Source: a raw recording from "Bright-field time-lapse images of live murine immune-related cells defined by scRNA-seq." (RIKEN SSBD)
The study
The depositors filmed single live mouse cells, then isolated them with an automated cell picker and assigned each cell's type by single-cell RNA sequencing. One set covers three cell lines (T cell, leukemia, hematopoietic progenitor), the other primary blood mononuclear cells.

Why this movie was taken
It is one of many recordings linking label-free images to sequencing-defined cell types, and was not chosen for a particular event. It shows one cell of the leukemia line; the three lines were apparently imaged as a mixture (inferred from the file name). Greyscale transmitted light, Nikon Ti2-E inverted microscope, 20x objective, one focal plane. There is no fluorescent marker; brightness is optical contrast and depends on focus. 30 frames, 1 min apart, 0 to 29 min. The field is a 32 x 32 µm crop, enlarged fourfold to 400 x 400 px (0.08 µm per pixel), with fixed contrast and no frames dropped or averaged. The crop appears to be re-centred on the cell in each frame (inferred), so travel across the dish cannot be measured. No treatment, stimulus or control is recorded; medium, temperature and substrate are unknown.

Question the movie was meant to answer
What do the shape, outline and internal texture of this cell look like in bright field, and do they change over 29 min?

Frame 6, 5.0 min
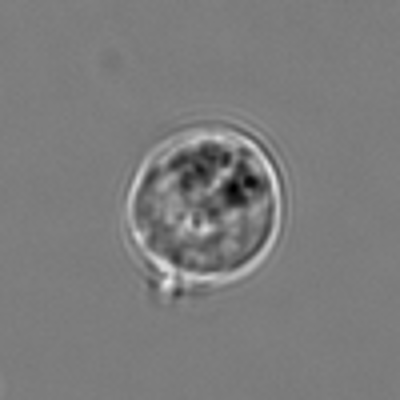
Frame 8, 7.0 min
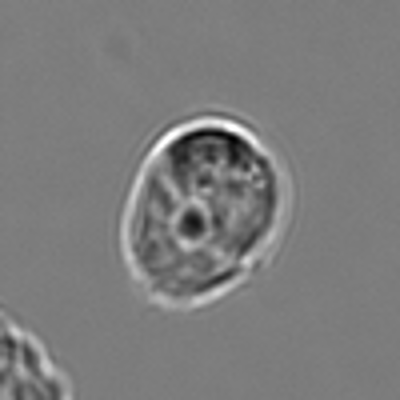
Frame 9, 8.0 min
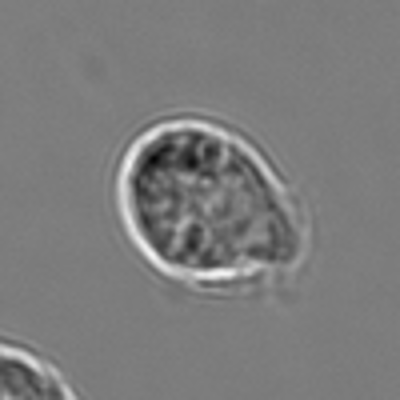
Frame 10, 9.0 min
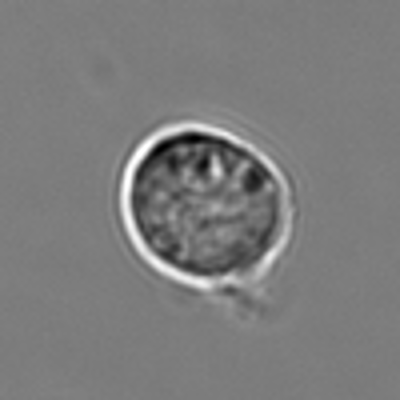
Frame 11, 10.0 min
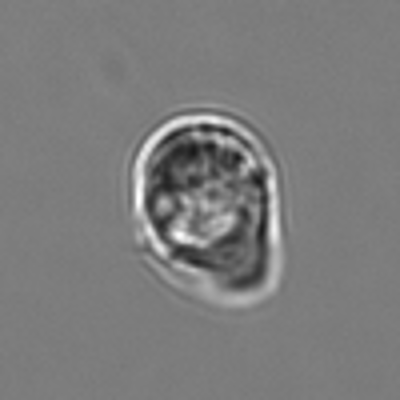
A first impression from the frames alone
The dominant protrusion site may travel around the margin in one direction, about once every 10 min. Frames: read by eye, the most active site shifts the same way (counterclockwise as displayed) in three runs. At 3-8 min it goes from a peak beside the granule pole to the first-flank crescent, a knob, processes at the lobe pole, then a corner toward the second flank. At 13-18 min it goes from a first-flank fringe to splayed processes, a lobe-pole cap, a fan on the far side, then a lobe at the granule pole. At 24-28 min it goes from a veil near the lobe pole to the lobe, a cone, a sheet on the second flank, then a cap farther along it. The runs start about 10-11 min apart. The notes describe switching poles and a sideways shift, but not a repeated direction. Inference: a circulating actin or contractility wave would convert 'no lasting front' into an orderly process. Weaknesses: several frames have two sites (7, 14, 19, 22, 24 min), 9-12 and 20-23 min break the order, and picking one site per frame invites selection. Three runs are few and 1 min sampling can alias direction.

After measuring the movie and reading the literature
Protrusion site shifts locally, but does not circulate
In one nearly round mouse leukemia cell the most active spot on the edge sometimes creeps the same way for a few minutes, but it also creeps back and jumps, so a steady one-way rotation about every ten minutes is not shown.

First, what could not be shown. Nothing here identifies a wave or its cause: there is no reporter, and one frame a minute cannot fix direction. The direction tests that could be run did not support one-way travel. All of this concerns one cell.

The bouts the first reader saw are real as displayed. The body is stable, near 6.7 um in radius, with lobes, crescents and fine processes in nearly every frame. I scored sites on frames shuffled, rotated and mirrored at random; having seen the movie, I was only semi-blind. All 3 cited windows travel counterclockwise (+225, +268, +248 degrees), but both windows between them travel clockwise (-185, -348). The net is +5 degrees in 29 steps, direction p 0.18, and the rise in autocorrelation at 9-11 minutes is within chance. Steady drift at 36 degrees per minute would have been detected with power of about 0.77 to 1.0, but a noisy 20 degrees per minute only 0.42.

Some measurements lean the reader's way. Resolving two-site frames counterclockwise gives p 0.064. After 12 minutes, nearest-site links run 13 to 4 counterclockwise, a window I chose after the fact. Small primary steps split 12 to 7, p 0.36. A weak or intermittent bias is therefore open; orderly circulation is not supported.

What partly survives is short-lived site memory. Nearest sites in successive frames lie 44 degrees apart against 65 by chance (p 0.0014), robust to scoring jitter. Yet it is not significant for primary sites alone (p 0.077), is absent in the first 15 minutes (p 0.42), and is gone by two minutes. Automated outlines show weak persistence here (r about 0.1, p 0.01-0.03) and stronger in 5 of 5 other movies, where slow shape change may suffice. It is neither specific nor surprising: position memory is described for amoeboid pseudopods, and perimeter-travelling protrusions for cells on substrates, the nearest known work.

Could the data handling have produced the pattern? No frames were averaged or dropped, and re-centring moves the cell without rotating it. Enlargement cannot create directed order. Passing debris contaminates automated outlines near 270 degrees after 14 minutes. Sampling and selection are the real dangers: a published 35 um/min wave would circle this 42 um perimeter in 1.2 minutes and could look like slow reverse drift, and picking windows omits the reversals. In-plane rolling is not seen in the 4 of 29 informative frame pairs; tumbling is untestable.

One-way travel appears in 0 of 5 other movies by the automated test. The record is silent. Verdict: bouts confirmed, one-way ten-minute circulation not supported.

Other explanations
1. Steady one-way circulating actin or contractility wave, about 10 min per turn. For: 3 of 3 cited windows at +225 to +268 deg. Against: 2 of 2 intervening windows clockwise, net +5 deg, no significant bias or period despite power of about 0.77-1.0 for that rate; 0 of 5 other movies. About 4%.
2. Intermittent or weak CCW bias in this cell. For: 12 versus 7 small steps, p 0.064 after favourable site choice, post-hoc 13:4 links after 12 min. Against: none survives as a preset test; one cell. Power for weak noisy drift is only 0.42, so it is not excluded. About 13%.
3. A faster wave aliased by 1-min sampling. A 42 um perimeter at the published 35 um/min of non-adherent Dictyostelium is circled in about 1.2 min; apparent +45 deg/min could be -315 deg/min (about 37 um/min). Untestable here. About 5%.
4. Whole-cell rolling with a fixed site. Only 4 of 29 frame pairs have interior correlation above null: rotations 0, 0, -9, +24 deg against protrusion steps 35, 10, 65, -3. Not shown as the cause in those 4; 25 pairs uninformative and out-of-plane tumbling untestable. About 3%.
5. Artefact of excerpting: see full report. It could not create the protrusions, but sampling and site picking could create the apparent order.

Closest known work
Nearest: PMC3914813 (opened at passages), transient lamellipodia model. Same: protrusions appear in all directions, travel along the perimeter in some cells, lateral waves round the circumference of spreading cells (citing Doebereiner 2006), and about 10 min for a whole lamellipodium cycle. Differs: cells on flat substrates, model; not a rounded leukemia cell.
PMC7465517 (opened at passages): pseudopod position memory, new pseudopods starting near previous ones, right/left alternation. Same: site memory. Differs: pseudopod-resolved data, not bright field at 1 min.
PMC3305346 (opened at passages): non-adherent Dictyostelium curvature waves, about 35 um/min, front to back on roughly alternating sides. Differs: not one-way circulation.
PMC12148041 (opened at passages): stochastic actomyosin waves at the rear of swimming Drosophila fat body cells. Differs: cell and location.
PMC7380942 (abstract opening only): RhoGTPase waves in migrating cells.
Left as new: nothing demonstrated; only an unproved handedness in one leukemia cell.

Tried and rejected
Automated argmax on outlines: threshold-dependent, debris-contaminated, mask failure at k15 and above. The synthetic controls in a check were built from those k15 profiles, so I rely on the a check power runs. Lag-1 angular cross-correlation: no significant asymmetry. Strict run counting: P 0.12. Interior texture rotation: mostly decorrelated at 1 min. Site choice favouring each direction: p 0.064. Memory at lags 2-4 (p 0.12-0.80), split windows and jitter. All p values uncorrected for the number of tests. Other movies not scored semi-blind; no second scorer.

